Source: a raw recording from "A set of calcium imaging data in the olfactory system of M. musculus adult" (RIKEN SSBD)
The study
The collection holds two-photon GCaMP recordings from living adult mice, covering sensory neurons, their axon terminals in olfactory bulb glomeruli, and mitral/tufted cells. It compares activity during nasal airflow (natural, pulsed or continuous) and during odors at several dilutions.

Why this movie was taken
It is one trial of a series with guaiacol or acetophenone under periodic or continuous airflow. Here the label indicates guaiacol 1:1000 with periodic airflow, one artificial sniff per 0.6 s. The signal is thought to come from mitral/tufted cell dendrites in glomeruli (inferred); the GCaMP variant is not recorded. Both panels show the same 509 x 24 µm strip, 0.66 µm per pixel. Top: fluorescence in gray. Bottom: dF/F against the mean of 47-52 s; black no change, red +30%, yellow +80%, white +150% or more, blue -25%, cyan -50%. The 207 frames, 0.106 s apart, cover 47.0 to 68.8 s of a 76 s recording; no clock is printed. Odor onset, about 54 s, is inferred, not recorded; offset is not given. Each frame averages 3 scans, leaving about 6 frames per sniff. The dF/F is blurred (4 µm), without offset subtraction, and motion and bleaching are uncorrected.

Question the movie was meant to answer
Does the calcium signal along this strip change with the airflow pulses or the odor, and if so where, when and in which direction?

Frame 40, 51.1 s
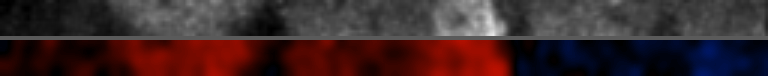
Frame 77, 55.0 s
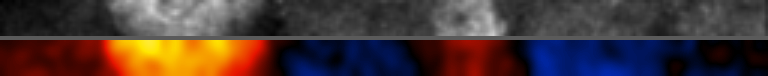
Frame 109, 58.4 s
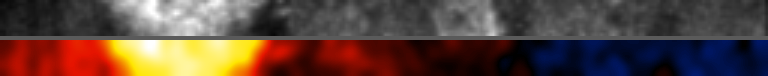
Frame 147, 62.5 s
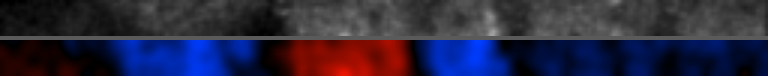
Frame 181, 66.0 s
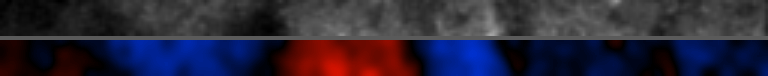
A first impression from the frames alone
Guaiacol excites the compact glomerulus for two sniffs, then progressively loses its drive and turns net negative while neighbours stay excited. Seen: peaks of about 40% on the first two odor sniffs shrink over successive sniffs to about 5% by 58.4 s, with troughs near -18%. The broad glomerulus keeps peaking near 140% and the intermediate territory near 40-50%. At 56.3-60.0 s a sharp border separates the raised intermediate territory from the lowered compact one. Earlier notes record the same decline in a repeat guaiacol trial. Inference: the reversal builds over several sniffs, so it fits accumulating lateral inhibition, or selective desensitisation of sensory neurons that are only weakly tuned to guaiacol. A fast, fixed inhibitory surround would act from the first sniff.

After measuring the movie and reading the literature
One glomerulus adapts to guaiacol, then undershoots
In one mouse, in all four trials with the odor guaiacol, a small smell-processing unit of the brain was first excited, then faded and sank below its starting level, but it still followed each puff of air and why it faded was not tested.

The tests that would decide the cause, imaging of sensory terminals and blocking of inhibition, cannot be run on these files. What follows is a confirmed pattern in one glomerulus with an untested mechanism.

The compact glomerulus is excited by guaiacol and then declines in 4 of 4 guaiacol trials and 0 of 2 acetophenone trials. In trial 87 sniff means start at +27%, reach zero near the fifth sniff and end the odor at -12%; trial 88 matches. Broad and intermediate territories stay excited. The pattern is net-negative during odor in 2 of 2 periodic trials but 0 of 2 continuous ones, where undershoot comes only after odor.

Could processing produce it? The colour blur and three-scan averaging cannot: the unblurred gray panel shows it in every third of the glomerulus, the dark gaps to its right do not sink with it, and internal contrast hardly changes. Averaging may reduce the sniff swing, but equally before and after. The excerpt does hide the end of recovery, the offset makes percentages approximate, and axial motion cannot be measured.

Three details of the first reading need changing. The glomerulus keeps following each pulse, with a swing of 20-22% against 36% before odor. The sharp border is partly timing, because compact lags intermediate by 0.13 s. And the fall continues after the odor to 64-66 s.

I favour adaptation in the glomerulus's own pathway, at about 50%. Odor and later airflow responses weaken together, while the intermediate airflow swing is unchanged, so the airflow did not fade. Compact does not rebound when broad turns off, and is spared when an adjacent territory is strongly excited by acetophenone.

Several measurements speak against me. After-depression follows clear excitation in only 3 of 5 territory-odor pairs. Guaiacol intermediate and far-left were excited without it. Broad hardly adapts during guaiacol. Broad is suppressed by acetophenone, with its swing cut from 0.17 to 0.05, without prior excitation, showing that inhibition or reduced input acts here too. Published polarity switches were seen in output, not input. Slow or odor-specific lateral inhibition therefore remains live, at about 30%.

The nearest paper opened, PMC8059884, reports adapting and biphasic glomeruli over successive inhalations, with output following glutamate input. The decline here is a new case of that kind. What remains as possibly new is that clean-airflow responses stay weak after odor in some glomeruli, 3 of 5 pairs in one field. The probable source paper (Iwata et al. 2017, by inference) could not be opened and may already show it.

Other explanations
(1) Accumulating lateral or feedback inhibition, about 30%. FOR: broad under acetophenone shows suppression without excitation exists in this field (2 of 2); compact crosses zero while broad is high; output-only switches are published. AGAINST: after broad collapses at about 61 s compact keeps falling, with no rebound, in 4 of 4 guaiacol trials; under acetophenone compact is spared while adjacent right-hand territory rises to 0.7-0.8. Slow or odor-specific inhibition survives both points.
(2) Slow intrinsic or local depression of mitral/tufted dendrites, not input, about 15%. Not separable from adaptation here.
(3) High-affinity sensory neurons driven to saturation or block, contained in the best explanation: intermediate under acetophenone (2 of 2) is excited for two sniffs, suppressed with its swing abolished (0.12 to 0.01), then rebounds to 0.4. Compact shows neither full loss of swing nor rebound in the file.
(4) Baseline effect: pulsed-air baseline includes a response that weakens, which helps make sniff means negative in periodic trials. It does not explain undershoot with continuous flow.
(5) Artefact, about 3%: axial motion cannot be measured in one plane, but contrast, gaps, and the acetophenone trials argue against it.

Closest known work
NEAREST: PMC8059884 (2021; passages opened). Same: adapting, facilitating and suppressive responses over successive inhalations, 3.5% of glomerulus-odor pairs biphasic, in mouse mitral/tufted glomeruli; calcium output follows glutamate input (r = 0.87 for the adaptation index). Differs: shorter odor, no guaiacol, no response to airflow pulses in the passages read.
PMC8474650 (Storace and Cohen 2021; passages opened). Same: excitation turning to suppression in 18 of 500 output measurements, not in input. Differs: across 3 s presentations, not sniffs within one.
PMC4585128 (2015; passages opened): habituation after 30 s odor attributed to peripheral neurons. Differs: later test pulses, no per-sniff reversal.
PMC4672005 (2015; passages opened): sniff-locked spiking changes after the first sniff. Differs: single units, awake.
PMC11908152 (2025; passages opened): suppression scales with excitation in other glomeruli. Differs: concentration, not sniff number.
PMC3610170 (2013; passages opened): this pattern not found in them.
PMC6666444 (Lecoq 2009): could not be opened.
LEFT AS NEW: only the lowered clean-airflow swing after odor, not found in the passages read.

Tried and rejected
Rejected as causes: in-plane motion, white saturation, wrong colour decoding, blur or edge leak, loss of airflow. Rejected as readings: sniff-phase reversal (lag moves only from 0.16 to 0.19-0.22 s); complete loss of drive; recovery when broad turns off (none); a general rule that after-depression follows own excitation (3 of 5 pairs). First motion script crashed and was rerun. Limits: brief trials, about 6 frames per sniff, sinusoid fits, unknown detector offset, axial motion unmeasured.

